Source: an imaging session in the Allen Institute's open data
# When the picture goes away: a lull and a rebound in the visual cortex of a sitting mouse

In this mouse, the largest collective response to a repeated picture came, on average, after the picture had gone. Averaged over eight pictures and 1,572 neurons of primary visual cortex, activity barely rose while the picture was on the screen. About a fifth of a second after it vanished, activity dropped at every recorded depth, then sprang back while the screen was still blank. The pictures differed greatly in which cells they drove, yet all eight ended in a lull, and the cells still carried the picture's identity when it was over.

The animal fidgeted often but hardly ever walked, and it licked so impatiently that it kept postponing its own rewards, sitting through as many as 149 flashes of one picture. The session is therefore a long look at a cortex adapted to its input, interrupted by a new picture or by the mouse's own movement.

## The circuit and the task

Signals from the eye pass through the thalamus and enter primary visual cortex mainly in layer 4. Layer 4 drives layers 2 and 3, where excitatory and inhibitory neurons are densely interconnected and send their output to other cortical areas. Above them lies layer 1, whose few neurons are inhibitory and sit among axons arriving from distant parts of the brain.

The mouse, a male of four and a half months, made the fast calcium indicator jGCaMP8s in neurons of all types, concentrated in their cell bodies. Eight stacked planes, each 400 µm wide, were imaged 9.5 times a second for an hour. The top plane, 43 µm deep, held 51 scattered cells, which I take to be layer 1 interneurons. The deepest, at 275 and 311 µm, probably lay near the border of layers 3 and 4. Below layer 1 most cells will be excitatory, but their types are unknown. Activity is given as percentage change in fluorescence (ΔF/F), after removal of the glow from surrounding tissue and of stray light from the screen.

The mouse was in training on a change detection task. One of eight natural pictures flashed for 250 ms, with 500 ms of grey between flashes. Licking when the picture changed earned water, and licking early delayed the change. There were 4,800 flashes and 144 changes, five of them with free water. Below, a "new" picture is the first flash after a change, and a "repeat" is the fifth or any later flash.

For 50 minutes the mouse caught 68 of 79 changes (86%), but it also licked at 39% of repeats that came after a comparable wait. In the last ten minutes it largely gave up, answering 13 of 60 changes and 1% of such repeats. It walked for only 84 seconds in all.

## The end of a picture sets off a lull

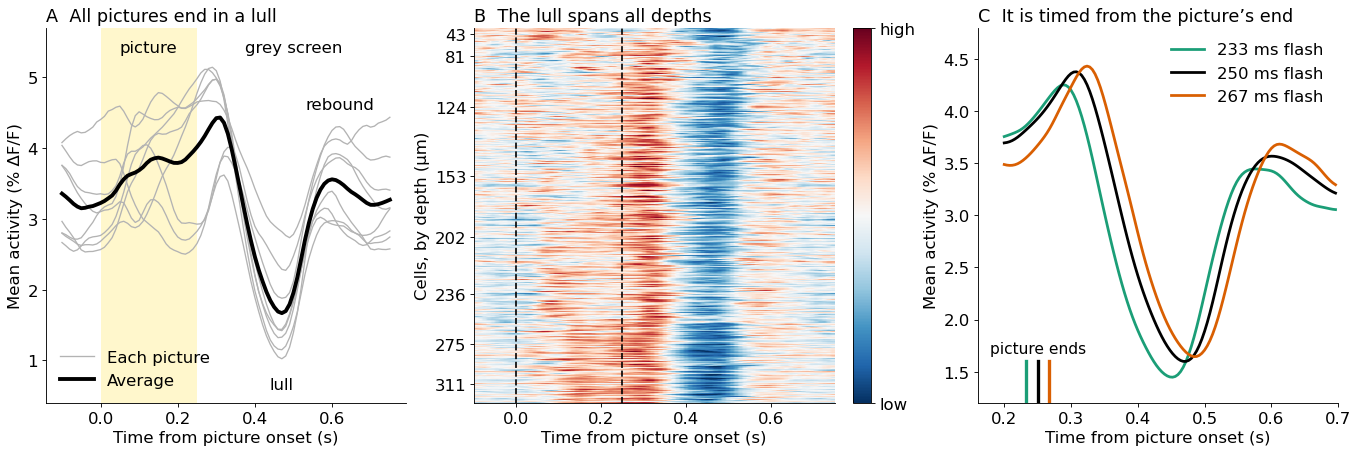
Mean activity stood at 3.2% before a repeat and 3.8% during it (panel A). It reached a brief peak of 4.4% about 55 ms after the picture disappeared, fell to 1.7% at 220 ms, and rebounded to 3.6% at 350 ms. Measured from the starting level, the fall was two and a half times the average rise during the picture, although three pictures raised activity at least as much as the lull lowered it. The population dropped below its starting level on 75% of individual flashes.

The lull reached all depths within about 20 ms (panel B). It took 39% of cells reliably below their starting level, while 8% remained above it. The first figure becomes 62% if less of the surrounding glow is discounted. By comparison, 27% of cells were reliably raised by the average repeat.

An accident of the display shows what triggers the sequence. Some flashes lasted one screen refresh less or more than intended, 233 or 267 ms. The longer flashes delayed the bottom of the lull by 34 ms relative to the shorter ones (95% interval 28 to 42 ms), and delayed the peak and rebound by 36 ms (panel C). All three are therefore timed from the picture's disappearance.

The lull is more than a visual response fading away. Two of the pictures lowered mean activity while they were on, and they were followed by the deepest falls below the starting level. Across all eight, the bottom came between 214 and 238 ms after the picture ended. It was also nearly full-sized when the mouse was neither licking nor moving the wheel, which argues against brain movement as its cause.

Other work offers a possible mechanism. Visual stimuli can evoke 3 to 5 Hz oscillations of membrane voltage in mouse visual cortex, during which neurons respond less (Einstein et al., 2017). Similar rhythms emerge as stimuli become familiar (Gao et al., 2021) and have been tied to the loop between thalamus and cortex (Nestvogel and McCormick, 2022), though their origin is debated. Here the peak and rebound were 0.29 s apart, one cycle at about 3.4 Hz. My guess is that the volley caused by the picture's disappearance starts one beat of this rhythm. Only five cells reliably peaked during the average lull, and the layer 1 interneurons fell with the rest. That hints at a withdrawal of excitation, although calcium could miss fast-spiking inhibitory cells, and a brief inhibitory burst with slow effects would look the same.

## Cells keep signalling the picture through the blank

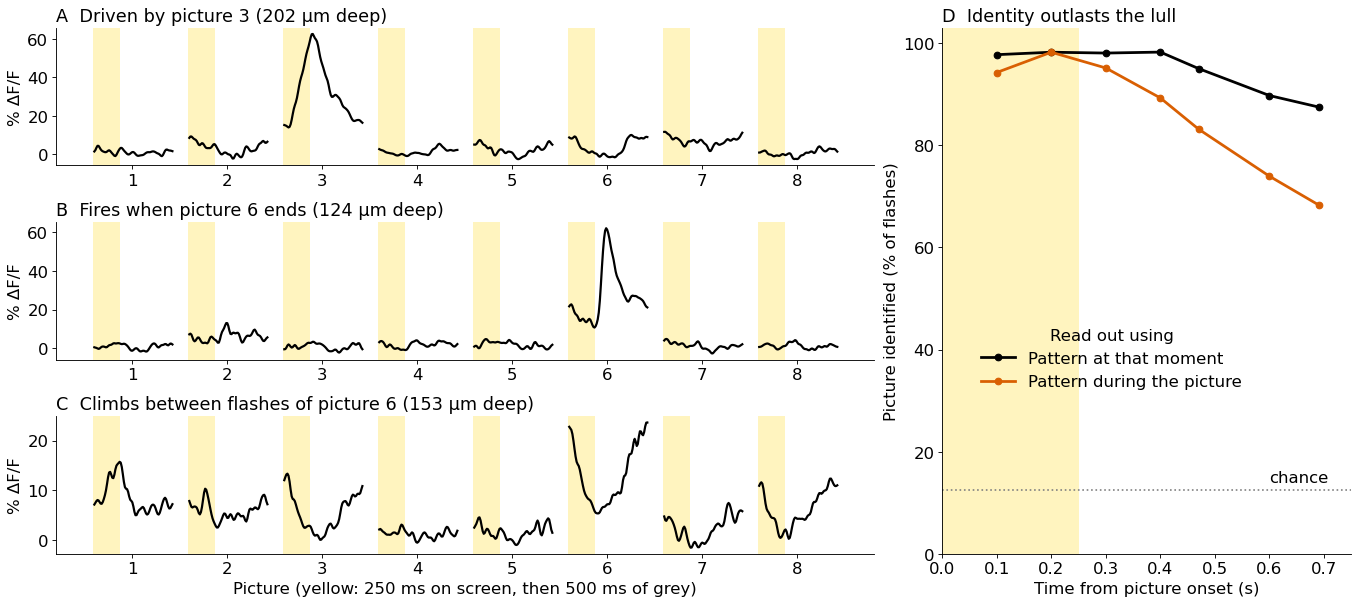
The lull did not wipe the slate. During the flash, 80% of cells distinguished among the pictures, and 66% still did so late in the grey interval. A single snapshot of the population identified the picture on 98% of flashes while it was visible, 95% at the bottom of the lull, and 87% at 440 ms after it had gone (panel D). Chance is 12.5%, and these scores come from stretches of the session that were not used to learn the patterns.

Some of this is to be expected, because calcium lingers after a cell has fired, as in panel A. The pattern present during the picture still identified it on 68% of flashes late in the blank. Firing inferred from the calcium scored 89% during the picture, only 47% in the lull, and about two thirds in the rebound. Among cells selective both during the picture and late in the blank, half preferred the same picture in both, against about 70% when one period was simply measured twice.

Lingering calcium cannot explain a signal that rises. Some cells fired at the disappearance of one particular picture (panel B). Others were pushed down during each flash and climbed through the blank, far more for some pictures than for others (panel C). About 11% of all cells rose after the lull to above their level during the picture, taking for each the picture that left it most active in the blank. This was usually not the picture that drove it best. Such cells were found at every depth. The late signal needed no build-up, since it identified the picture 85% of the time after the very first flash. It was also equally accurate before and after the mouse gave up (87% and 88%).

Such a trace could in principle be the memory against which the next picture is compared. Its indifference to the mouse's effort suggests something more automatic. One guess is that cells released from picture-specific inhibition rebound in a picture-specific way. Modelling of this task has favoured a memory held in depressed synapses over one held in sustained firing (Hu et al., 2021). This session shows that picture-specific firing is available in the blank, but not that the mouse uses it.

## Repetition leaves little net drive in the upper layers

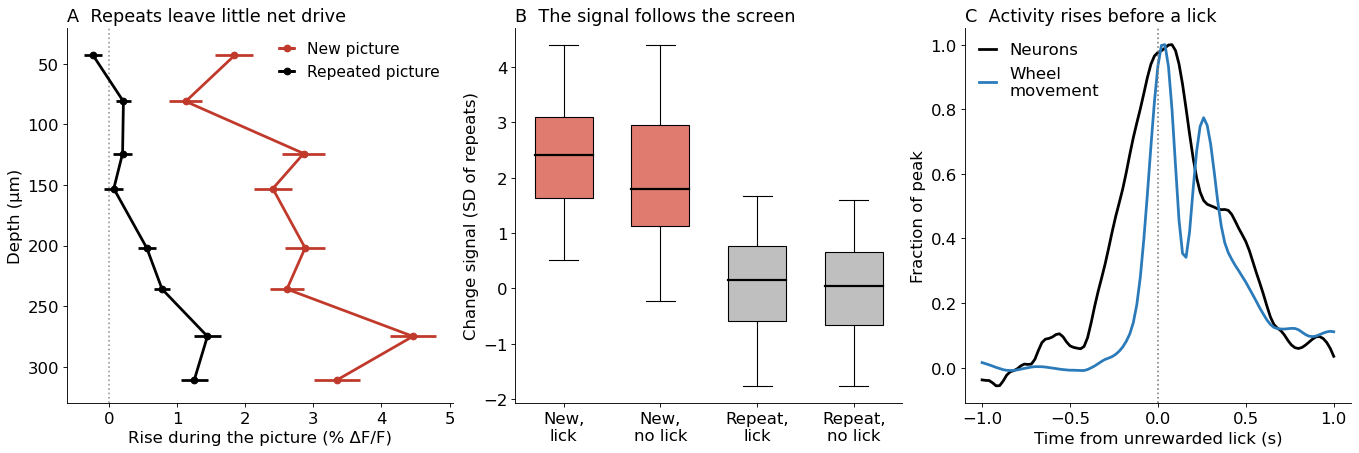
A new picture raised mean activity by 2.8 percentage points. The second flash raised it by 1.1, and later repeats by about 0.6. From the third flash on, the rise shrank mainly because the level before the flash crept up. In all, 28% of cells were reliably more active for a new picture than for its fifth and sixth flashes, and just one cell showed the reverse.

That much is standard for the task. Less expected was how the remainder depended on depth (panel A). From 124 µm down, repetition removed a similar amount everywhere, roughly 2 to 3 points. That left 34% of the response to a new picture at 275 to 311 µm (95% interval 30 to 41%), 24% at 202 to 236 µm, and only 5% at 124 to 153 µm (2 to 9%). The weakly responding plane at 81 µm broke the trend, keeping about a fifth. In layer 1, repeats slightly lowered activity although new pictures raised it.

The upper layers had not stopped seeing. Fifty cells from the planes at 124 or 153 µm identified a repeated picture about half the time, as well as fifty cells from the deepest planes did. The most strongly driven tenth of these upper cells kept about 30% of their response, against about half in the deepest planes. But repeats pushed down as many upper cells as they raised, so the average total barely moved.

The long waits also exposed a slower decline. In 24 runs of at least 60 flashes, cells driven by the current picture fell to about two thirds of their first-flash activity by the fifth to eighth flash, and to about half after 25 to 45 seconds.

Synaptic depression that compounds from layer 4 upward could produce this pattern. So could inhibition that cancels repeated input more completely near the surface. The recording cannot separate the two. Either way, the summed activity of the upper layers would give a downstream area a simple, if noisy, signal that something has changed.

## The cortex reported changes that the mouse ignored

The mouse's two kinds of error had little to do with the response to change (panel B above). A signal that weighted cells by their sensitivity to change ranked a detected change above a repeat 93% of the time, where 50% is chance. It ranked a missed change above a repeat 89% of the time. Plain summed activity managed about 80% for both. The mean rise was 2.9 points for 81 detected changes and 2.7 for 58 missed ones. But 47 of those misses came in the final minutes, when changes followed shorter runs of repeats, so motivation and adaptation are entangled.

Conversely, 433 repeats that drew a mistaken lick began like other repeats. The weighted signal separated them from repeats without a lick only 53% of the time. This patch of cortex gave little sign that the mouse had falsely seen a change.

When the mouse gave up, the lull and rebound continued, but the cells dimmed. In the last ten minutes 78% were fainter than in the ten before. The average drop was about the depth of the lull and was largest in layer 1, while the focus held steady. Cells may have fired less once the mouse stopped licking and fidgeting, though blood flow can also alter brightness.

## A wave of activity precedes the mouse's movements

Although mistaken licks did not come with a change signal, they came with a signal of their own (panel C above). Around 724 unrewarded licks that followed a pause, 40% of cells rose above what the picture alone would predict, and 5% fell. The wave recruited 65% of layer 1 cells and 59% of cells in the deepest plane, but only a fifth to a third at 81 to 153 µm.

Its peak, 1.6 points, was more than twice the mean response to a repeat. On average it reached half height about 0.2 s before the lick, and about 0.15 s before the jerk of the wheel that accompanied nearly every such lick. For licks near the start of a flash, however, wave and wheel rose together. The wave was just as large with the smallest jerks, which makes shaking of the brain an unlikely explanation. When the mouse began licking just after a flash, the wave lifted the bottom of the lull to 0.1 points below the starting level instead of 1.6, although activity still dipped from its raised peak.

The wave seems to mark the start of movement rather than licking itself. Continued licking for water left the lull at full depth. Sixty wheel jerks made from rest without any lick came with a wave about three quarters as large, while jerks amid other fidgeting brought a weaker one. Movement signals are known to spread across the dorsal cortex (Zatka-Haas et al., 2021). Input from motor areas or from arousal systems is a plausible source here, though an earlier eye or face movement could also contribute.

## Walking favoured the picture over the rebound

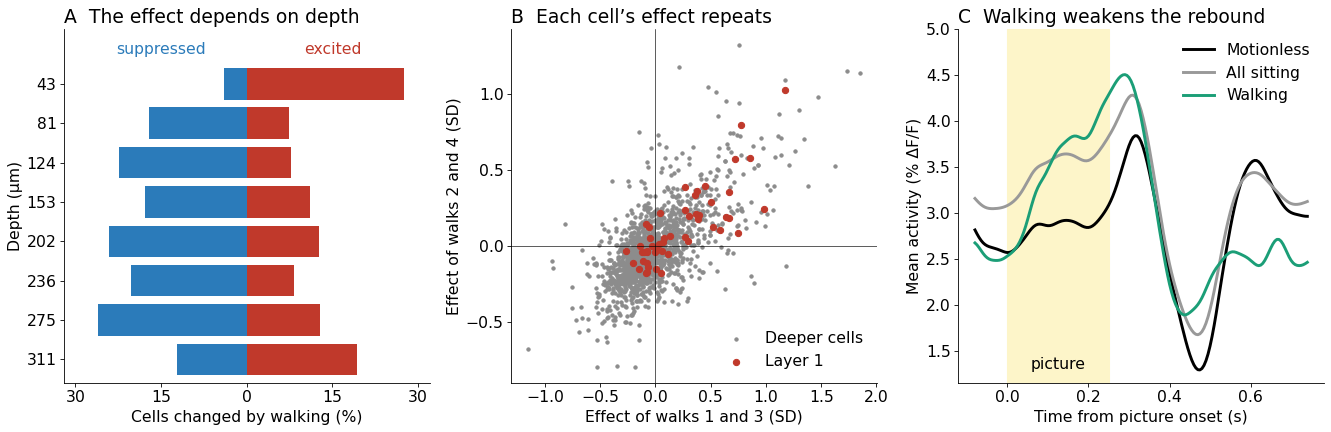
This mouse's four slow walks, at about 7 cm/s, left mean activity essentially unchanged and suppressed more cells (20%) than they excited (12%). Depth again mattered (panel A). In layer 1, 14 of 51 cells were excited and only two suppressed. From 124 to 275 µm, suppressed cells outnumbered excited ones by 22% to 10%. In the deepest plane the balance reversed, with 19% excited and 12% suppressed. The walks were brief, but each cell's response was repeatable: effects measured in two walks correlated at about 0.7 with those in the other two (panel B).

Walking shifted activity from the blank to the picture (panel C). Locomotion is known to boost visual responses, and it did so here. From a similar starting level, activity during the picture reached 3.8%, against 2.9% for the same pictures when the mouse was motionless. Cells driven by the picture were about a fifth more active in each walk. Licks and fidgets raised activity too, so that sitting as a whole gave 3.6%. The rebound from the lull shrank from about 1.5 points while sitting to 0.7, and it shrank in all four walks.

A weaker rebound would fit a rhythm that movement damps, although the 3 to 5 Hz rhythm also occurs in aroused mice (Einstein et al., 2017). Layer 1 interneurons, excited by walking, might supply some of the suppression below them, but that link is a guess.

## The walking cells act together even at rest

Apart from their responses to the pictures, cells were mostly independent. The average pair's fluctuations correlated at only 0.02. This rose to about 0.05 for pairs with very similar picture preferences, and it declined only gently with distance, from 0.03 for neighbours to 0.02 beyond 200 µm. The strongest shared fluctuation moved 90% of cells in the same direction but accounted for just 3% of the variance. The cells most involved in it tended to be those recruited before licks.

One group stood out. The 189 cells excited by walking stayed correlated with one another when the mouse was not walking, at 0.10. Licks and fidgets supplied part of this, but with the mouse motionless it was still 0.06, three times the general level. Their correlation with the cells suppressed by walking was zero. The balance between these two groups drifted over a few seconds and followed small fidgets of the wheel (correlation 0.45).

That balance also weakly foretold the next rebound. When the resting cortex looked least like the walking cortex, the rebound averaged 1.7 points. When it looked most like it, the rebound averaged about 1.2. Walking thus appears to be the far end of a range of states that the circuit also moves through while the animal sits. Arousal is the obvious candidate, but pupil size was not available to confirm it.

## What one session can say

These measurements come from one column of cortex in one mouse on one day. The timing of the lull rests on more than 4,000 flashes, whereas the walking results rest on four bouts and the layer 1 results on 51 cells. Calcium is a slowed and imperfect report of firing, so the underlying pause probably begins earlier than the dip seen here. No unfamiliar picture set was shown, which leaves open whether training created the lull. No flashes were omitted either, so cells that climb through the blank may be echoing the last picture or anticipating the next, as one class of interneuron appears to do in this task (Garrett et al., 2020).

What the session does show is that the grey interval was no resting baseline for this circuit. It held the largest collective swing of the average cycle, a readable trace of the picture, and a rebound that varied with the animal's state.

